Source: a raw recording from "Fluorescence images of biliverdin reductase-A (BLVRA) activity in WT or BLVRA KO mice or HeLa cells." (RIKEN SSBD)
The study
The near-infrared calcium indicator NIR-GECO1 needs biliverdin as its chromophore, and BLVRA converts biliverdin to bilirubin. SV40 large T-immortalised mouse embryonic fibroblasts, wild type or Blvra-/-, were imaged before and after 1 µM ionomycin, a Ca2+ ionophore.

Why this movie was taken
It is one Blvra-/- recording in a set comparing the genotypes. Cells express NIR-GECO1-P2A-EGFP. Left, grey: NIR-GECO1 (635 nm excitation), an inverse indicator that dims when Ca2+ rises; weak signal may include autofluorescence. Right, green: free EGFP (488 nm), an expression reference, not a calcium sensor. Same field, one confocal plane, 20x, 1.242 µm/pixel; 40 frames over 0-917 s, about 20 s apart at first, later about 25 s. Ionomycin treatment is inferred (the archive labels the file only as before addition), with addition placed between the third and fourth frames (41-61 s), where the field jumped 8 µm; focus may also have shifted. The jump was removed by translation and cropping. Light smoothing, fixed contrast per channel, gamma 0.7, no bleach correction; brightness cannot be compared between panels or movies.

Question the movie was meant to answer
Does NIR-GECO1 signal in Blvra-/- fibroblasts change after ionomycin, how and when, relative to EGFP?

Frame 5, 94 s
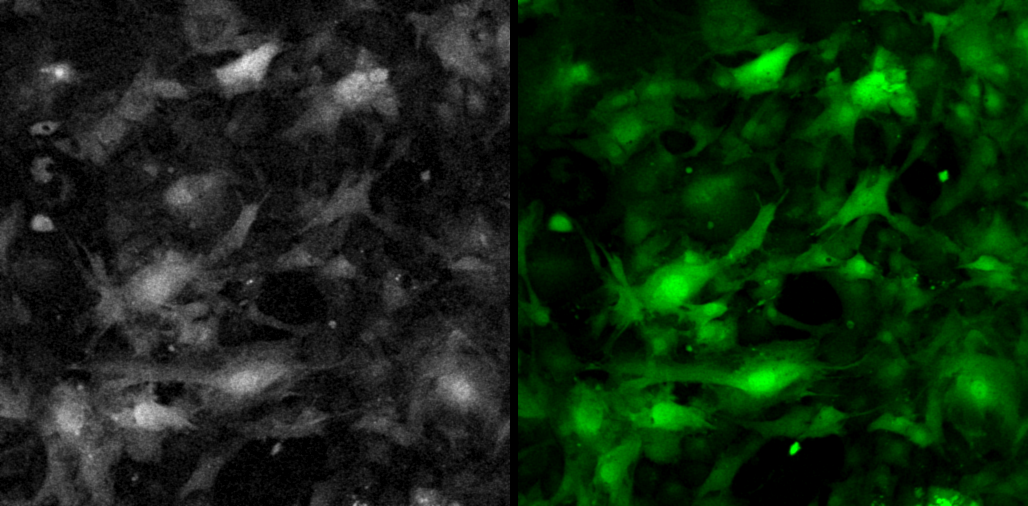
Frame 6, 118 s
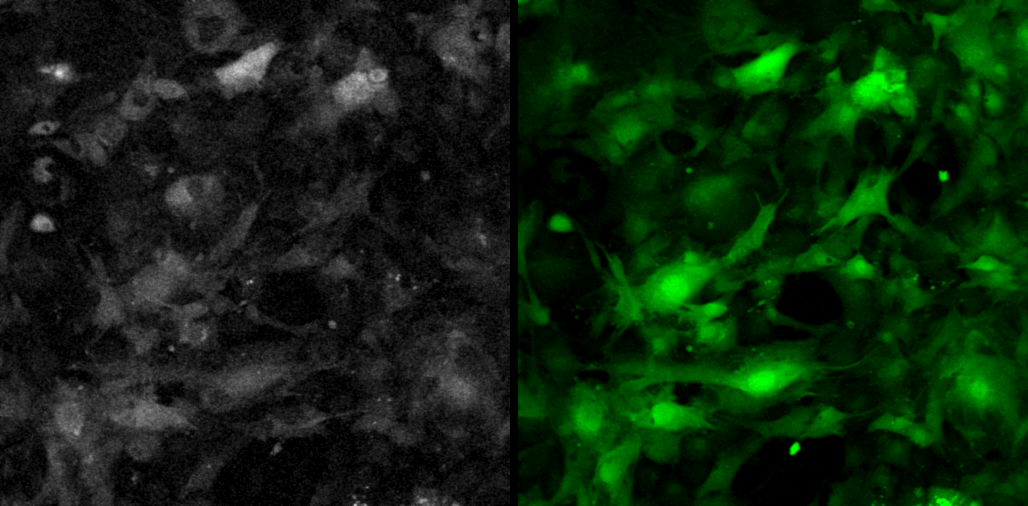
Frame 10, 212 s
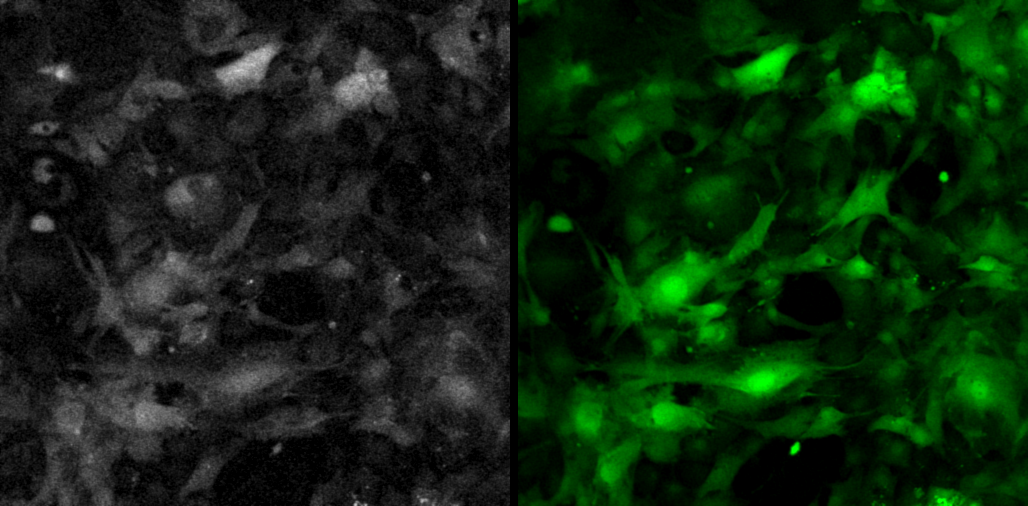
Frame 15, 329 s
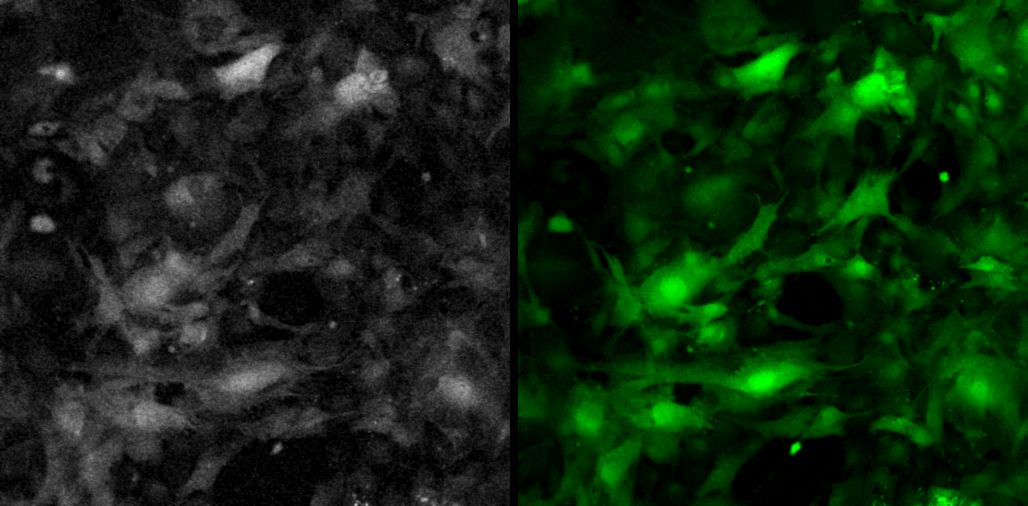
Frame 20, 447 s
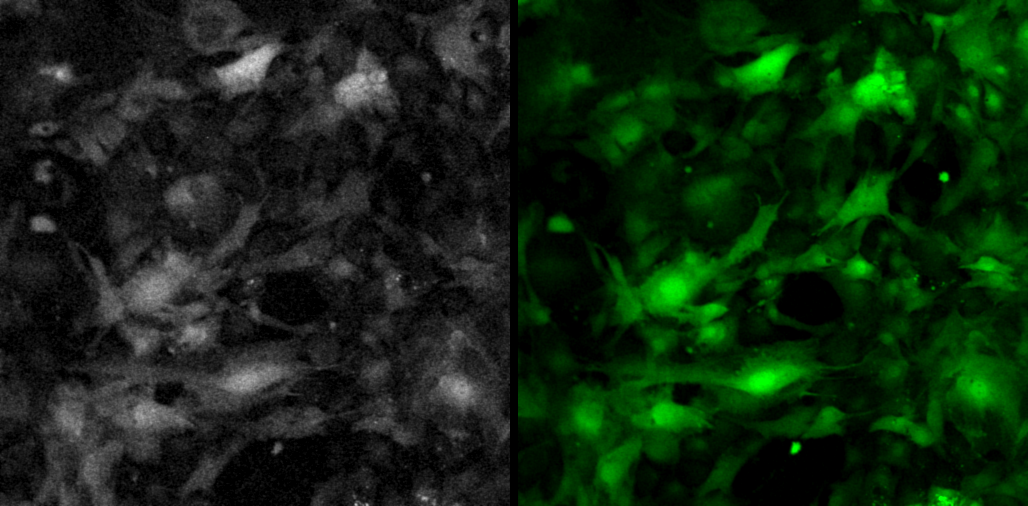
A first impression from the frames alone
One cell's NIR-GECO1 turns from a filled body into a ring with a brighter rim, then its hollow refills and becomes its bright centre. Seen: this cell is filled before the response. From about frame 6 to 12 it is a ring with a bright crescent on one side. The hollow then refills, roughly over frames 13-17, and the centre stays bright to the end. The notes record this cell's large, late recovery but not the reversal of its pattern. Inference: if the hollow is the nucleus, nuclear sensor dimmed more and came back later than the perinuclear signal, so nuclear Ca2+ may have cleared with its own delay. Alternatives are one Ca2+ fall unmasking nuclear sensor against a constant autofluorescent rim, a response near sensor saturation, or the cell rounding up or moving in focus.

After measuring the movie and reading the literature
Fading calcium sensor exposes one cell's steadier rim
When the calcium sensor dims in this one cell, a rim whose glow falls less stands out for a few minutes before the centre brightens again; a change in cell shape or focus adds to the refilling, and a separate timing of calcium in the nucleus is not shown.

The tests that would decide this (DNA stain, z-stack, targeted sensors) cannot be run on this movie. The claim is about one cell.

Ionomycin raises Ca2+ and NIR-GECO1 dims. The first reader saw a small Blvra-/- fibroblast turn from filled body to ring with a bright crescent, then refill, and suggested delayed nuclear Ca2+ clearance.

Seen: the reversal is real. Crescent/lobe NIR goes from 0.75 to 1.79 at frames 6-9, about 1 at 13-15, and 0.66 at the end, while EGFP only drifts from about 0.8 to 0.56. NIR-EGFP pattern correlation runs 0.99, 0.59, 0.98. But EGFP already shows lobe, gap and crescent at baseline, its gap also refills (0.81 to 1.27), and the lobe peak shifts about 6 um. Shape or focus helps the refilling, and the late bright centre is largely the baseline pattern returning.

The target does not need a delay. Half-recovery differs by about one frame (0-2 frames with varied masks). A no-lag line from frames 6-40 predicts the unused crescent baseline (1.425 against 1.40). Four of four measured rim cells, chosen for having rims, keep roughly twice or more of their rim signal relative to their centre; a spindle control gives 1.04. Two nearly EGFP-negative cells have rings, one wild type. A less Ca2+-responsive residue, exposed as the sensor dims, is the likely cause; its identity is inferred.

Against this: the no-lag line predicts the other three rims too low (0.82, 0.94, 0.84 of observed), their centres trail by 6, -1 and 3 frames with poor fits, a fixed raw offset fails in the target, and equal baseline NIR/EGFP in rim and lobe argues against simple NIR autofluorescence. Delays below about 100 s could be missed.

The pattern is uncommon: 4 of 53 other windows here, 3 of 65 in BVRAKO3, 0 of 48 in BVRAKO1, as an upper bound.

Processing: one plane through a changing cell can produce part of the refilling, and display clipping changes how sharp the ring looks. Smoothing of 0.7 px is too small to create it. Averaging frames was mine; the ring is also visible in single frames.

The source paper (PMC10511041) gives whole-cell dimming only. PMC1950097 found no nuclear-envelope delay in neurons. What remains is an ordinary display of residual signal and shape change in one cell; the nuclear reading is unsupported, not disproved.

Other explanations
1. Local difference in sensor response (compartment floor, saturation, or truly lower rim Ca2+): about 20%. For: equal baseline NIR/EGFP, and a residue that scales with EGFP better than a constant one does. Against: rings in nearly EGFP-negative cells; a nearly constant rim in the arc cell (63 to 61 units).
2. Separate, later nuclear Ca2+ clearance: about 10%. For: the centre's half-recovery trails the rim by 1 frame in the target (0-2), 6 frames in the top ring cell and 3 in the BVRAKO1 ring; -1 in the arc cell and 0 in the spindle control. Against: the other rims recover so little that their lags are poorly defined; in the target the lag interval includes zero (-65 to 160 s) and a no-lag line predicts its baseline. The lag scan is weak: a synthetic 120 s lead gives -39 to 160 s, so delays below about 100 s are not excluded. No nuclear marker.
3. Shape or focus as the whole cause: about 5%. Shown as a contributor in EGFP, but EGFP never shows the crescent brighter than the lobe.
4. Noise, splice, saturation or bleaching: close to zero for the reversal, which lasts about 7 frames in unsaturated pixels.

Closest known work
PMC1950097 (opened, passages): nearest on the question. In hippocampal neurons Ca2+ crossed the nuclear envelope with no detectable delay. Different cells, uncaging and a fast dye; here a knockout fibroblast, ionomycin, minutes. 
PMC10511041 (opened): source study; same cells, sensor and drug, whole-cell values only. 
PMC7723245 (opened, passages): NIR-GECO variants in HeLa with ionomycin; signal-to-autofluorescence in worms. No ring reversal in the passages read. 
PMC6373492, PMC4405540 (abstract openings only): nuclear Ca2+ in cardiomyocytes. 
PMC9809949 (abstract opening only): autofluorescent storage material, a lead only.
Left as new: only a description of one cell's transient pattern, with no new mechanism established.

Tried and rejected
Fixed offset in raw NIR: fails at baseline and end. Extending the no-lag line to other rim cells: predicts 3 of 3 too low, two of them clearly. Lag scan with synthetic leads: right medians, intervals of 100 s or more. Crescent tracking by NIR maximum: unreliable once the crescent fades. Candidate rings at three BVRAKO3 places: not convincing by eye. Nucleus from EGFP alone: not established.

